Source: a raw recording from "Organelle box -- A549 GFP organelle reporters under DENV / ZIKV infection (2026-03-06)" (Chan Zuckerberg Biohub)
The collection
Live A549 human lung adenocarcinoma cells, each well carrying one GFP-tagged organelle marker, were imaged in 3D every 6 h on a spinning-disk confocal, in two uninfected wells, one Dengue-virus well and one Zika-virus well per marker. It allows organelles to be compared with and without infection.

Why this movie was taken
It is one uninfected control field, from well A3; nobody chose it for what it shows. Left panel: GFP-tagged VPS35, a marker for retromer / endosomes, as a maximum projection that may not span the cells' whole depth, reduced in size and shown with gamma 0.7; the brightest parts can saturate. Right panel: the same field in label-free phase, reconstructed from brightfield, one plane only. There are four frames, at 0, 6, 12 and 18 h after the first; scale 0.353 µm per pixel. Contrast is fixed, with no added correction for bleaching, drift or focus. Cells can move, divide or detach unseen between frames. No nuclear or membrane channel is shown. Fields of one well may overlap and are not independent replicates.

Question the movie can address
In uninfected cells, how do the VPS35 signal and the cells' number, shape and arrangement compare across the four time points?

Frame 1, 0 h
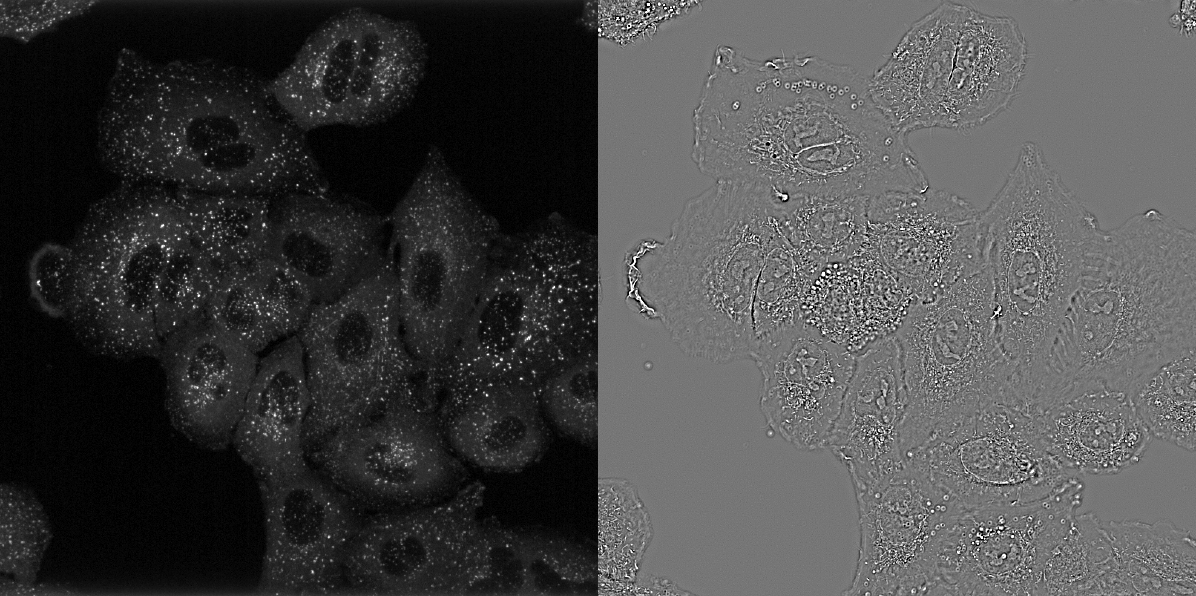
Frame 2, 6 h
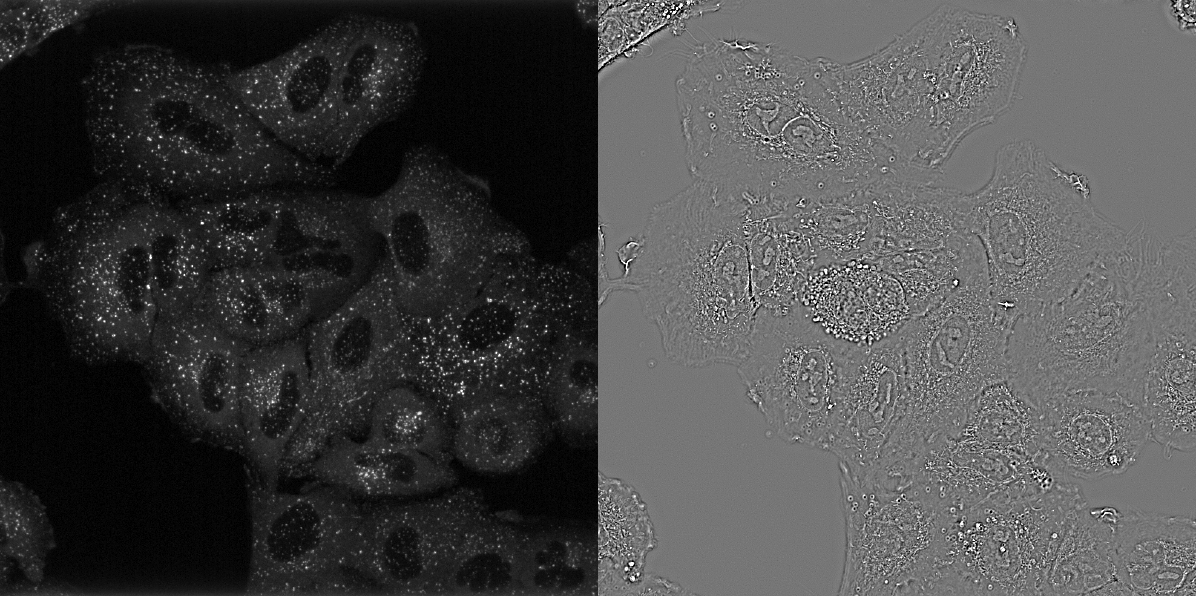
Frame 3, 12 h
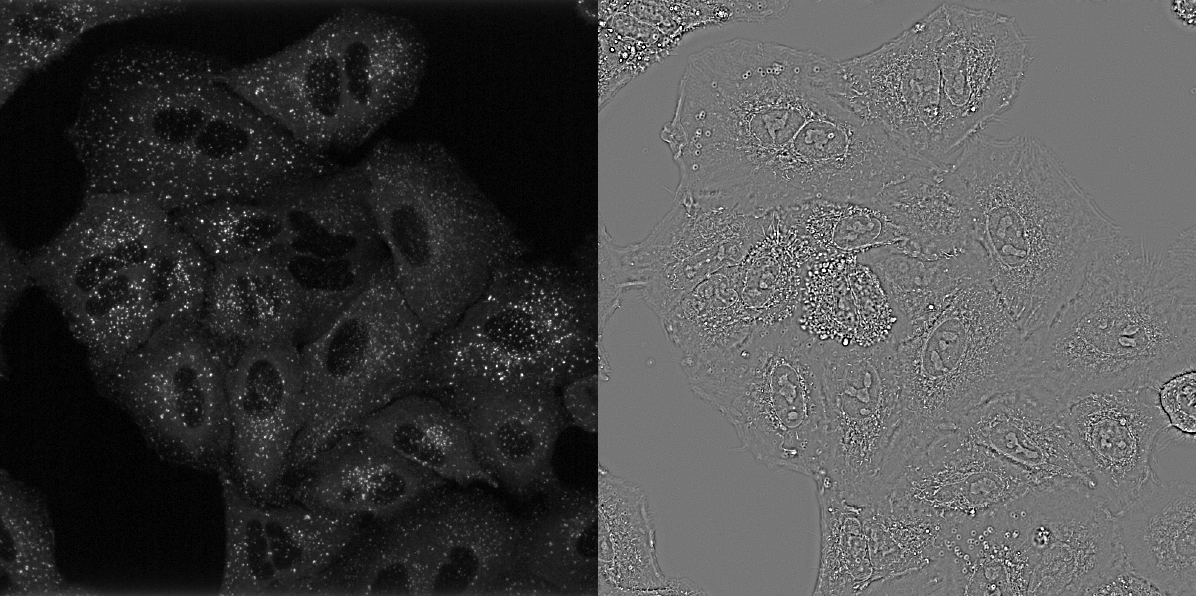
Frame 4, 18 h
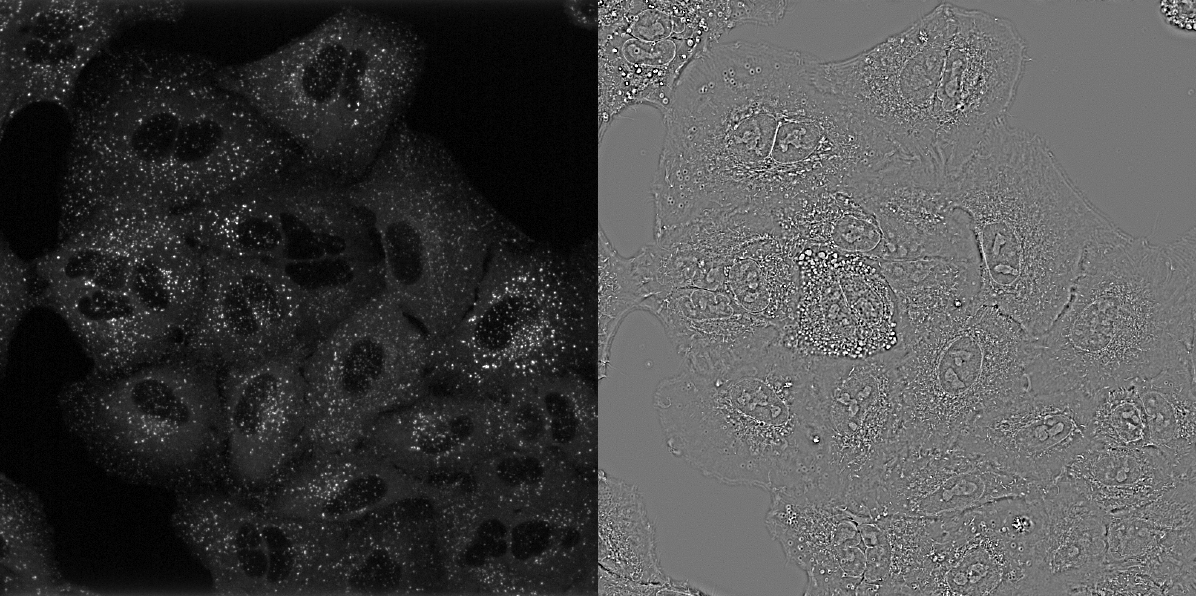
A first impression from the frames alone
One oval nucleus becomes two lobed, interlocking nuclei whose odd shape lasts at least 12 h. At 0 h this cell has one smooth oval marker-free nucleus. At 6, 12 and 18 h it has two closely apposed marker-free bodies. The upper one is boot-shaped with a tapering lobe and the lower one is elongated. Phase shows a boundary between them. Ordinary daughter nuclei usually round up and move apart within hours, but these keep nearly the same facing outlines over three time points. Inference: a faulty division (lagging chromatin, incomplete cytokinesis, chromatin bridge) or lasting mechanical deformation under a very flat cell. Less likely, one body is a vacuole. A549 cells are aneuploid, so segregation errors are plausible.

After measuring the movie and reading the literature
Newly divided cancer cell keeps odd, paired nuclei
In an uninfected lung cancer cell sheet, one cell's oval nucleus is replaced within six hours by two nuclei pressed side by side, one of them odd-shaped, most simply a division that fell between two frames; all three comparison divisions examined also gave at least one lobed daughter nucleus.

Three tests this finding needs could not be run: no DNA label, no membrane label, no z-stack. Cause is therefore inferred throughout. It concerns one cell.

What is seen: one oval nucleus at 0 h; from 6 h two dark bodies side by side. Both exclude the marker about as strongly as other nuclei and show nucleolus-like bodies in phase, so a vacuole is unlikely. The simplest reading is a division between frames. Rounding was not caught.

The stated shape persistence is half right. From 6 to 12 h both nuclei changed outline more than the references (overlap 0.58 against 0.64 to 0.90; 0.53 to 0.57 on repeat), a narrow margin. From 12 to 18 h they were as stable as ordinary nuclei. The lower nucleus is normally convex from 12 h. The upper one goes from clearly lobed (0.66) to 0.83, the bottom of the reference range.

The premise that ordinary daughters round up promptly was tested on three other divisions, chosen by eye. In 3 of 3, at least one daughter was lobed in the first frame after division, and in 2 of 3 the sisters differed. Against an entirely ordinary reading, only 1 of 3 still had so lobed a daughter six hours later, and neither of two daughters followed to twelve hours did. The target is thus at the extreme of a very small sample, both in initial lobing and in duration. Close pairing is common: touching pairs were measured in two further movies, and the top-left cell here shows one.

One cell or two is undecided. GFP dips to the right of the nuclei are weak and inconsistent (0.76 to 0.95), while a known border is plain in the same frames. That mildly favours a binucleate cell, but touching sisters need not leave a gap. No strand joins the nuclei, and they lie parallel to their interface rather than stretched across it.

Could the display have made it? The maximum projection could make nuclei that overlap at different heights appear touching, hide a thin membrane, or alter outlines where cytoplasm lies above; it is unlikely to create two bodies with nucleoli in a separate phase plane. Gamma was inverted before measuring. Size reduction limits gaps to about 0.4 um, and six-hour sampling hides the mitosis.

The record has no paper. The nearest paper opened, PMC10308086, describes nuclear shape changing with spreading after mitosis; failed cytokinesis and lobed nuclei with mitotic defects are also in print. What remains is an anecdote. The archive's predicted nucleus and membrane channels and raw z-stack are the cheapest next check.

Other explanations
1) Failed or incomplete cytokinesis giving one binucleate cell (about 40%). For: nuclei apposed 12 h. GFP test for a border right of the nuclei: dip ratio 0.90/0.82 at 6 h, 0.94/0.76 at 12 h, 0.83/0.95 at 18 h in two column bands; weak, inconsistent dips, whereas the known border with the right-hand neighbour is seen as a clear step at all times. Against: the 0.76 dip at 12 h lies near the end of the phase line, and close sister cells need not leave a dark gap. The test does not decide.
2) Faulty segregation shaping the upper nucleus (about 20%, can coincide with 1). For: nearly pinched-off right lobe at 18 h and longer persistence than in the comparison divisions. Against: no DNA label, no strand seen; lobing follows other divisions too, whose own fidelity is equally untested.
3) Pressing by neighbours or the flat cell keeping the shape (about 25% as main cause). For: a granular cell abuts on the left; local GFP ring falls 58 to about 43 over 0-12 h, as flattening would give, though one ring is 49 at 18 h. Untested without z.
4) Split without mitosis, or two overlapping nuclei at 0 h (about 8%). Against: single oval outline in both channels at 0 h; area more than doubles. But single reference nuclei also changed much (peaked cell 140 to 219, right cell 232 to 171 um2), so area alone is weak evidence.
5) Vacuole or hole (under 5%): nucleolus-like bodies and nuclear GFP level in both.
6) Drift, focus or splice (under 3%): neighbours remain identifiable, moving up to about 32 px between frames.

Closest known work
Nearest opened: PMC10308086 (passages): nuclear shapes arise from cumulative deformation after mitosis, from rounded just after division to shapes following the cell, flat in flat cells. Same: shape changes as cells spread after division. Differs: modelling; describes rounded, not lobed, early nuclei, and no sister pairs. Left as new: only an anecdote, one A549 pair with one nucleus lobed for 12 h.
PMC4910772 (opened, passages): live imaging of binucleate cells after cytokinesis was blocked by long nanotube fibres in MDA-435 cells; 0% binucleate in the untreated control. Differs: induced, other line, DNA-labelled.
PMC12528419 (opened, passages): nuclei joined by chromatin bridges elongate along the bridge. Differs: here both nuclei are elongated along their shared interface, which does not favour a stretched bridge.
PMC5870926 (opened, passages): lobulated, elongated nuclei and mitotic defects after KPNA7 loss. Differs: knock-down.
PMC7289584 (opened, no match for the words sought; abstract only): failed coordination of envelope re-formation and segregation gives aberrant nuclei.
PMC11755469 (not opened, abstract): two neighbouring mononucleate cells can be mistaken for one binucleate cell, the ambiguity here.

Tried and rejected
Global threshold segmentation failed for the dim target nuclei and picked cell borders; single-seed segmentation merged the bodies; replaced by line-seeded watershed and repeated at three thresholds, of which 0.6 leaked. Global phase correlation gave implausible shifts. Column minima gave no continuous phase line; a horizontal-line filter showed it mainly at the nuclear interface. In a check the other6 6 h d1 outline fell on a neighbour and the two nuclei of other2 12 h were not measured; both were re-measured in a check. In other2 12 h a separate small dark body was left unassigned. A ring detector for rounded cells found the two known rounded cells (other6 0 h at 282,359; other2 6 h at 273,310) but also many granular cells and edges, so it cannot count divisions; no census was made. My earlier statements that references change little in area and that nuclei move under 20 px were wrong and are corrected.

